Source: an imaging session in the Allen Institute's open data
# Deep visual cortex keeps working when the mouse quits, and fades when she stands still

Thirty-seven minutes into an hour of watching pictures for water, a mouse gave up. She had been licking at 92% of the picture changes, and now she licked at 8%. The excitatory cells deep in her primary visual cortex carried on much as before. They identified the picture on 120 of the 121 changes she let pass during the hour, and they still responded more to a change than to a repeat.

Something far more trivial did quieten them. When she stopped running for more than about a second and a half, nearly two thirds of their responses disappeared. In this patch of cortex, whether the animal was moving mattered much more than whether she was doing the task.

## The circuit and the experiment

The 184 cells lay in one plane 375 µm below the surface, around the top of layer 5, although the layer was not confirmed. Excitatory cells at this depth combine input from the thalamus and the upper layers, and many send the result to other cortical areas or out of the cortex.

The mouse, a four-month-old female, ran freely on a disc with her head fixed. One of eight familiar photographs flashed for 250 ms every 750 ms, with grey in between. A lick when the photograph changed earned water, and a premature lick postponed the change. She had seen these images in twelve earlier sessions. This was, however, the first day on which flashes were occasionally left out, 158 in all. Five minutes of grey screen came before and after the task, and ten showings of a 30-second film ended the session.

The cells made the calcium indicator GCaMP6f and were imaged 31 times a second. An "event" here is a clear calcium transient, and a cell "answers" a flash when an event follows it. Events probably reflect bursts, since this kind of imaging often detects fewer than one in ten isolated spikes (Huang et al., 2021, eLife). The neuropil, the mesh of axons and dendrites between the cell bodies, gave a second signal that pools many neurons. Its glow was subtracted from each cell and is treated separately.

## A small core of cells carries the picture

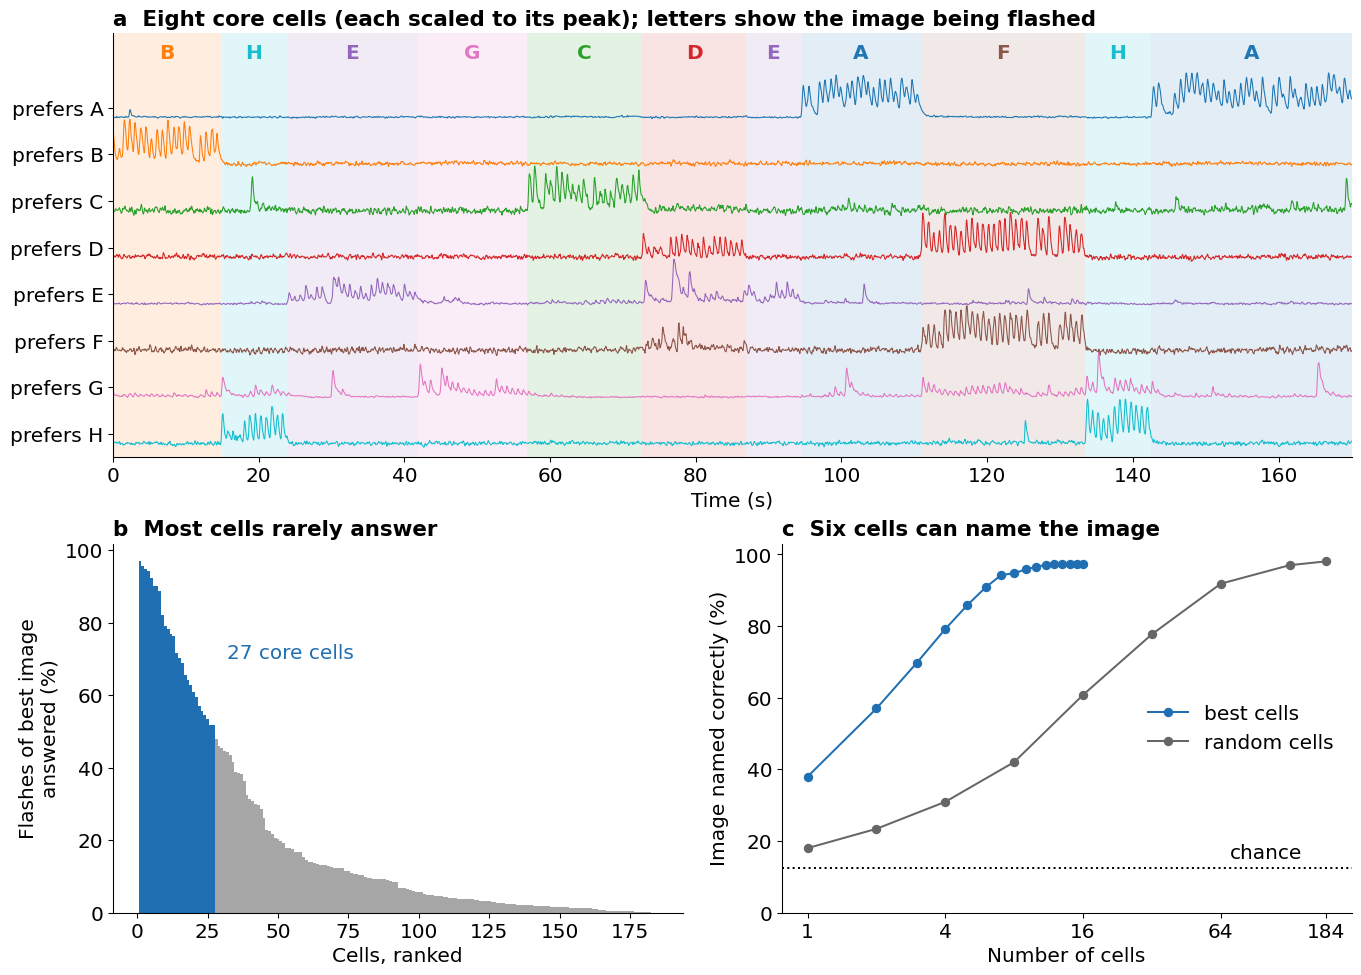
An ordinary flash drew events from about seven cells, under 4% of the population. The work was shared very unequally. During the task the median cell produced 1.3 events a minute and the busiest 33, and 19 cells produced half of all events. A typical event raised a cell's fluorescence by 29% and lasted 0.3 s at half height. The largest one in a hundred raised it by about 200% or more.

Most cells, 143 of 184, distinguished among the images better than chance, but few did so dependably. Only 27 fired on more than half the showings of their best image, counting the grey interval after it (panel b). Every image was the favourite of between one and four of these core cells, and about a quarter of them dependably answered other images too. Some were almost perfect detectors: one answered 466 of 492 flashes of its image and 3 of 4,155 flashes of the others. Core cells also resisted repetition. While the mouse was working, they fired on 87% of first showings of their best image and still on 73% after thirty or more repeats.

Very few cells were therefore needed to tell which image was on the screen (panel c). On flashes held out for testing, the best six cells named it 91% of the time, against a chance level of 12.5%. It took about 64 randomly chosen cells to match them, and all 184 reached 98%. The code was also redundant, since the population without its core still reached 93%, or about 70% from clear events alone. Cells that preferred the same image were no closer together than other cells.

A small set of strongly responsive cells is known to be enough to represent a natural image in this area (Yoshida and Ohki, 2020, Nature Communications). The likely reason is that a photograph matches the receptive fields of only a few cells well enough to make them burst every time. Whether training sharpened these particular cells cannot be told from one day.

## Responses collapse one to two seconds after running stops

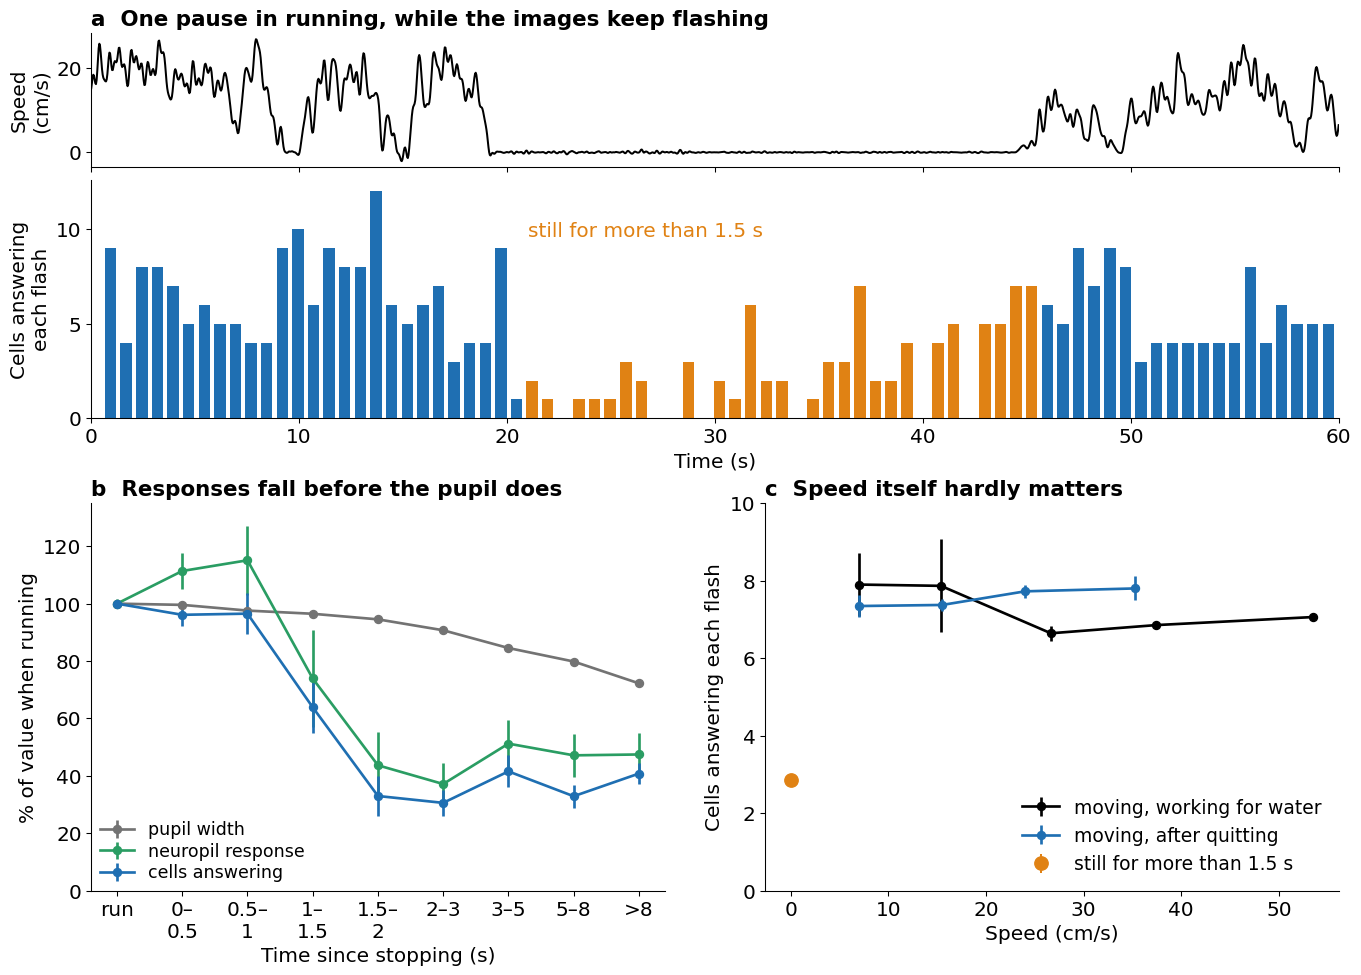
After quitting, the mouse alternated between running and resting while the images kept coming. This separates the effect of movement from that of reward. While she ran, 7.7 cells answered each repeated flash. Once she had been still for 1.5 s, only 2.9 did. The fall appeared in all 31 such pauses and in 62 of the 72 cells active enough to judge in either state. The other ten went the opposite way, answering at least twice as often at rest. The most dependable cells went from answering 79% of flashes of their favoured images to 19%, and the neuropil response halved.

Information was lost too. The population named the image correctly on all 1,147 of these flashes during running and on 76% of the 241 during rest. The state itself was easy to read: 16 random cells told running from rest 77% of the time, and the whole population 95%.

The effect behaved like a switch with a delay (panels b and c). Speed hardly mattered, with 6.6 to 7.9 cells answering at speeds from about 7 to over 50 cm/s. For the first second after a stop the response was intact, at 7.4 cells. It fell to 4.9 in the next half second and to 2.5 in the half second after that. Recovery began a few tenths of a second before the disc moved again, and was complete within half a second of her setting off.

The pupil, the usual gauge of arousal, did not track the collapse, although it responds too slowly to rule out a sudden drop in arousal. It had narrowed by only about 6% when the collapse was complete, and it went on shrinking for many seconds with no further loss of response. At matched pupil size, 7.8 cells answered during running and 2.7 during rest. Her gaze shifted when she stopped, but the difference held at matched eye position. The tissue also moved sideways by about 3 µm. A small accompanying change of focus could dim single cells, but it would hardly halve the response of the diffuse neuropil.

Responses also fell when she stopped to drink. The three flashes after a reward drew 3.9 cells each, against 7.9 after changes that she ignored and ran through, so this was not simply adaptation to the new image. Nor was it simply the same switch. Only about four cells answered within the first second of a drinking stop, when an unrewarded stop left the response intact. Reward, drinking or the abruptness of the halt must add something, and this session cannot separate them.

Running is well known to strengthen visual responses in mice, and acetylcholine is one candidate cause. Axons that release it in visual cortex signal whether the animal is moving rather than how fast, and stimulating them enhances responses in layer 5 but not in layer 2/3 (Yogesh and Keller, 2024, eLife). The delay seen here could be the time such a signal takes to fade. That is a guess, since no transmitter was measured, and those axons lagged the start of running by about half a second, too late to explain the early recovery. Part of the effect may be inherited from the thalamus.

## A changed image prolongs the core response and recruits quiet cells

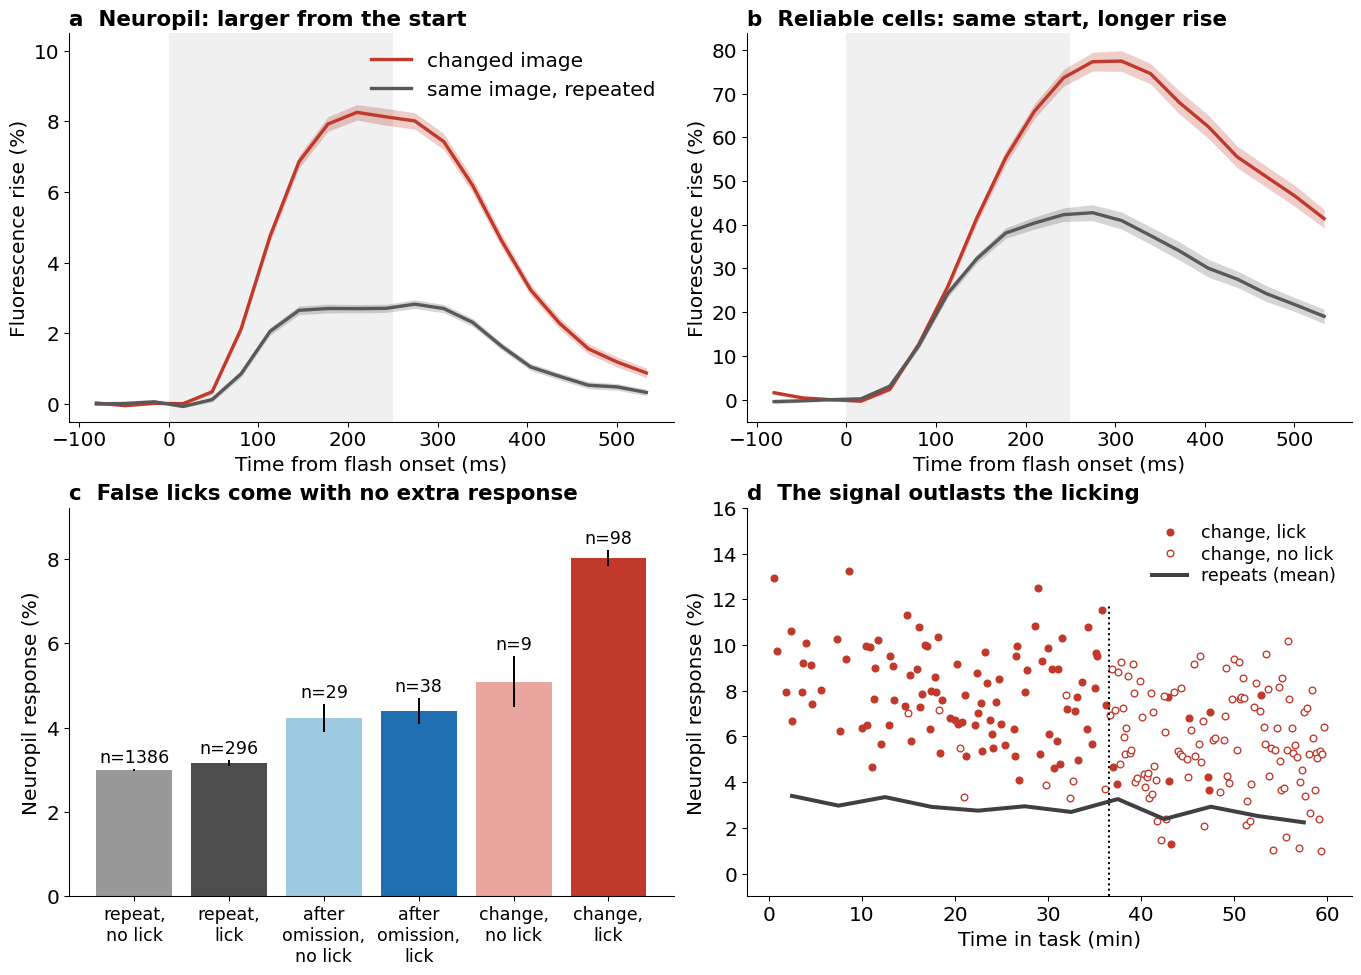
While the mouse was working, the neuropil brightened by 7.8% for a newly changed image and by 2.7% for the same image at the end of its run of repeats. That is a factor of 2.9 (95% interval 2.7 to 3.1). The difference was plain by 80 ms (panel a), long before the typical lick at about 310 ms.

The dependable cells behaved differently (panel b). Once the fading glow of the previous flash is allowed for, they began their responses to changes and repeats almost identically, rising by 26% and 24% at about 110 ms. The two parted only at about 145 ms. After a repeat the rise soon levelled off, reaching 43%, whereas after a change it continued to 77%. Repetition left the start of their response alone and cut its continuation short.

A change also brought in cells that normally ignored that image. Among cells that answered fewer than a tenth of its repeats, the number active rose from 1.0 to 3.3 per flash. Among cells that answered at least half, it rose only from 4.3 to 4.8. Most of the additional active cells thus came from the quiet majority.

Identity and change are therefore carried in different ways. Identity lies in which few cells fire, and change lies in how much the whole tissue responds. Across the session, neuropil brightness alone separated changes from repeats 87% of the time, where chance is 50%. The summed events of all 184 cells managed 77%, and 16 random cells only 63%.

Earlier work on this task proposed that synapses weakened by repetition serve as the memory of the last image, so that a new image arrives through fresh synapses (Hu et al., 2021, PLoS Computational Biology). The early neuropil difference fits that idea. Plausibly, a core cell receives so much drive that even weakened input launches its first spikes, while sustained firing, and any firing in poorly matched cells, needs the input at full strength. Inhibition that grows with repetition could give the same pattern.

## The change signal outlasts the will to respond

The mouse licked at 98 of 107 changes before she quit and at 10 of 122 afterwards. She had drunk about 0.7 ml by then and may simply have had enough. She did not seem drowsy: her median speed fell from 37 to 14 cm/s, but her pupil gradually became 40% wider.

Changes that she ignored while still moving evoked 2.2 times the neuropil response of repeats (interval 1.9 to 2.5). The signal had weakened, but it had been weakening all along, from 9.4% in the first ten minutes to 6.1% in the last (panel d above, where the dotted line marks quitting). Between the five minutes before and after that line, counting only changes met on the move, licking fell from 14 of 18 to 2 of 26. The neuropil response fell by about a fifth, from 7.4% to 6.1%.

Engagement may still contribute. In the cell bodies, the advantage of changes over repeats in summed event size fell from 2.2-fold to 1.6-fold, partly because responses to repeats grew. Their change response dropped at quitting by more than a steady trend would predict, which was not clearly so for the neuropil. Slow drift of the focus makes that comparison uncertain. Either way, the circuit went on detecting changes without any lick or reward, so the decision to ignore them was probably made downstream.

## False licks do not start as false signals here

While working, the mouse was impulsive and licked at 18% of ordinary repeats. If those errors arose in this circuit, the flashes that provoked them should have looked like changes. They did not (panel c above). The neuropil response was 3.2% on repeats with a lick and 3.0% on those without, far from the 8.0% of a detected change. The early pattern of activity across all cells predicted these licks hardly better than chance. They did depend on waiting, rising from 12% within two seconds of her last lick to 23% after three seconds or more, which suggests that she was guessing when the next change was due.

Omissions provoked another kind of error. She licked at only 2 of 54 empty slots, but at 38 of 67 flashes that followed one, or 57%, although the image was unchanged. This pattern is known, and is expected if synapses partly recover during the longer pause (Hu et al., 2021). The neuropil response did recover, to 4.3%, about a quarter of the way from a repeat to a change. Yet it was nearly the same whether she licked or not, 4.4% against 4.2%. Recovery may make such flashes tempting, but its size in this patch did not settle her choice.

One result points the other way. The nine changes she missed while still working evoked weak responses, 5.1% against 8.0%. Six were changes to the one photograph that drove this patch least, and about half of the gap remained after allowing for image, time and speed. Some true misses may therefore be sensory failures, though nine trials are thin evidence.

## Some cells fire in the gaps, and a few climb through omissions

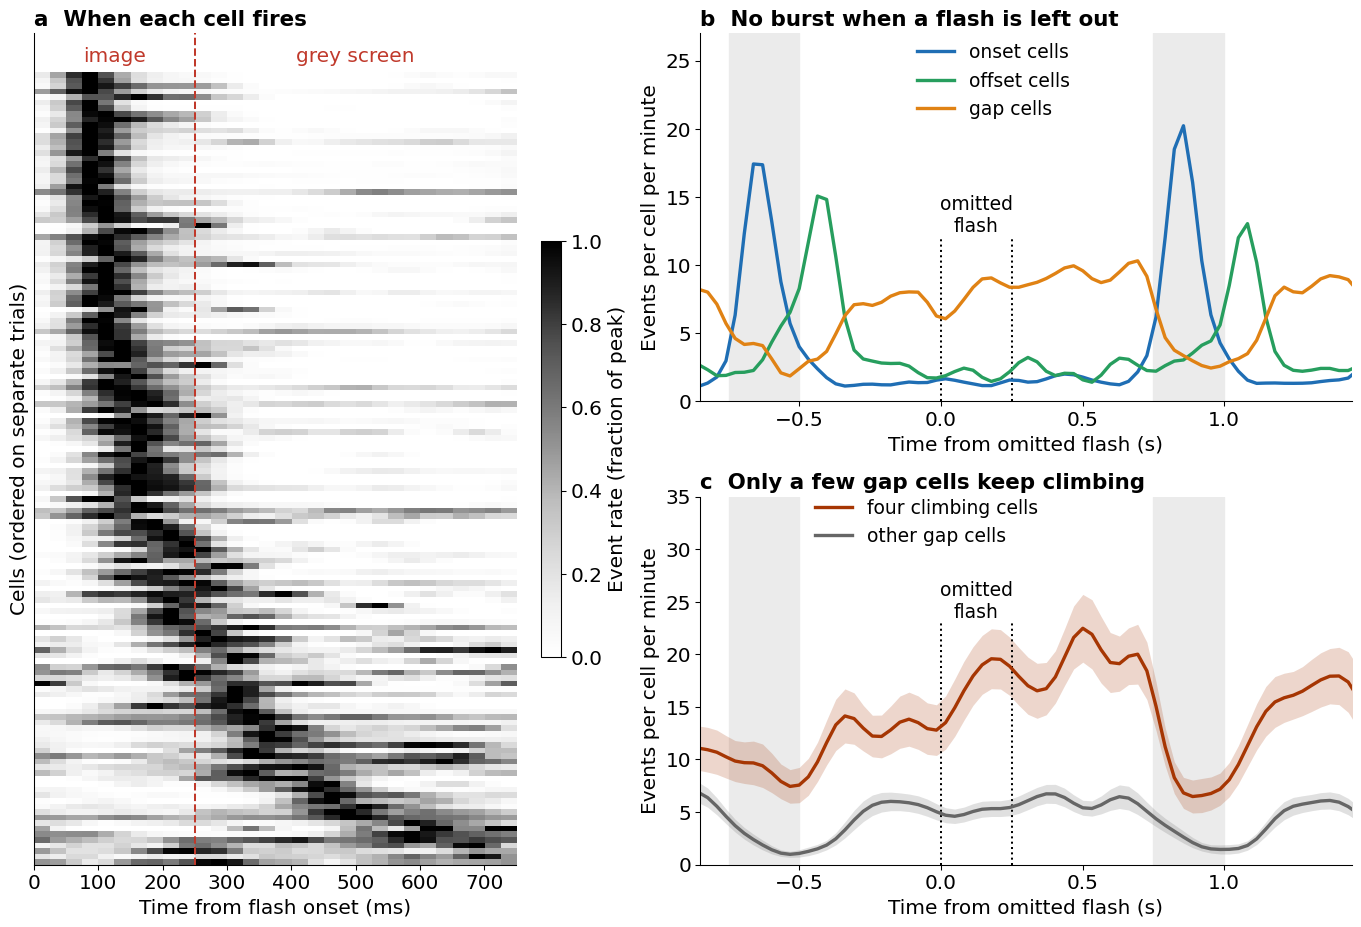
Of the 149 cells whose events were locked to the flash cycle, 104 fired mainly during the image, typically about 140 ms after its onset. Another 26 fired just after it vanished, typically about 60 ms later. The remaining 19 fired in the grey gap. Nine in ten cells kept their class between separate halves of the trials.

Gap cells averaged about 3 events a minute during an image and 7 late in a normal gap. When a flash was omitted they carried on, reaching 9.2, until the next image cut them back (panel b). The extra rise came from just four cells, which climbed from 13 to 21 events a minute while the rest held steady at about 6 (panel c). The population gave no burst at the moment the missing image was due, even on this first day of omissions. Only seven cells were reliably more active in omitted cycles than in ordinary ones.

Gap cells could also fire without any image. On the grey screen after the task, when the mouse mostly rested, their median rate was 4.2 events a minute, ten times that of onset cells. Before the task, when she was running and the focus was probably different, most were nearly silent. The simplest reading is that each image inhibits them and they then escape, with some rebound. No expectation is required. Electrical recordings in this task likewise show visual cortical firing ramping straight through omissions (Nitzan and Buzsáki, 2025, Science Advances).

The gaps were not wholly empty of content, as most gap cells fired differently depending on the image being repeated. Newly starting events across the population identified the image 95% of the time during a flash, 45% early in the gap and 23% late in it. A full second after the image had gone, during omissions, they still gave 22%, where shuffled labels gave at most 18%. This faint trace could be an image-specific rebound, and nothing here shows that the mouse used it.

## Many quiet cells answer a different stimulus

Eighty-two cells, 45% of the population, fired on fewer than one in twenty showings of even their best photograph. Fifty of them nevertheless followed the film, brightening at consistent moments across its showings. Many did so faintly, and only about 30 showed it in clear events. One cell, though, produced a single event in an hour of photographs and 46 in five minutes of film. In all, 128 cells followed the film, although the mouse stood still for 84% of it, and reliability for the photographs said little about reliability for the film (rank correlation 0.18).

Twenty-five cells showed no detectable relation to the photographs at all, and 16 of those followed the film. Just nine cells, 5%, responded to nothing shown, and even they had occasional events. Silence during the task probably means that eight still pictures sample very little of what these cells prefer. The true silent fraction is likely to be higher, because a cell that never fires is hard to find by calcium imaging.

## How far this goes

These are correlations from one plane in one mouse on one day. The field slid sideways by 44 µm during the task and apparently shifted in depth too, as cells that brightened tended to become more responsive. Some cells counted as quiet may therefore have been out of focus for part of the hour, and the comings and goings of individual cells should not be read as plasticity. The image code survived this: a readout built on the first 18 minutes was 91% correct in the last 18. The effects of stopping and of image changes rest on comparisons among interleaved flashes, which slow drift cannot produce, and they are the firmest results of the session.

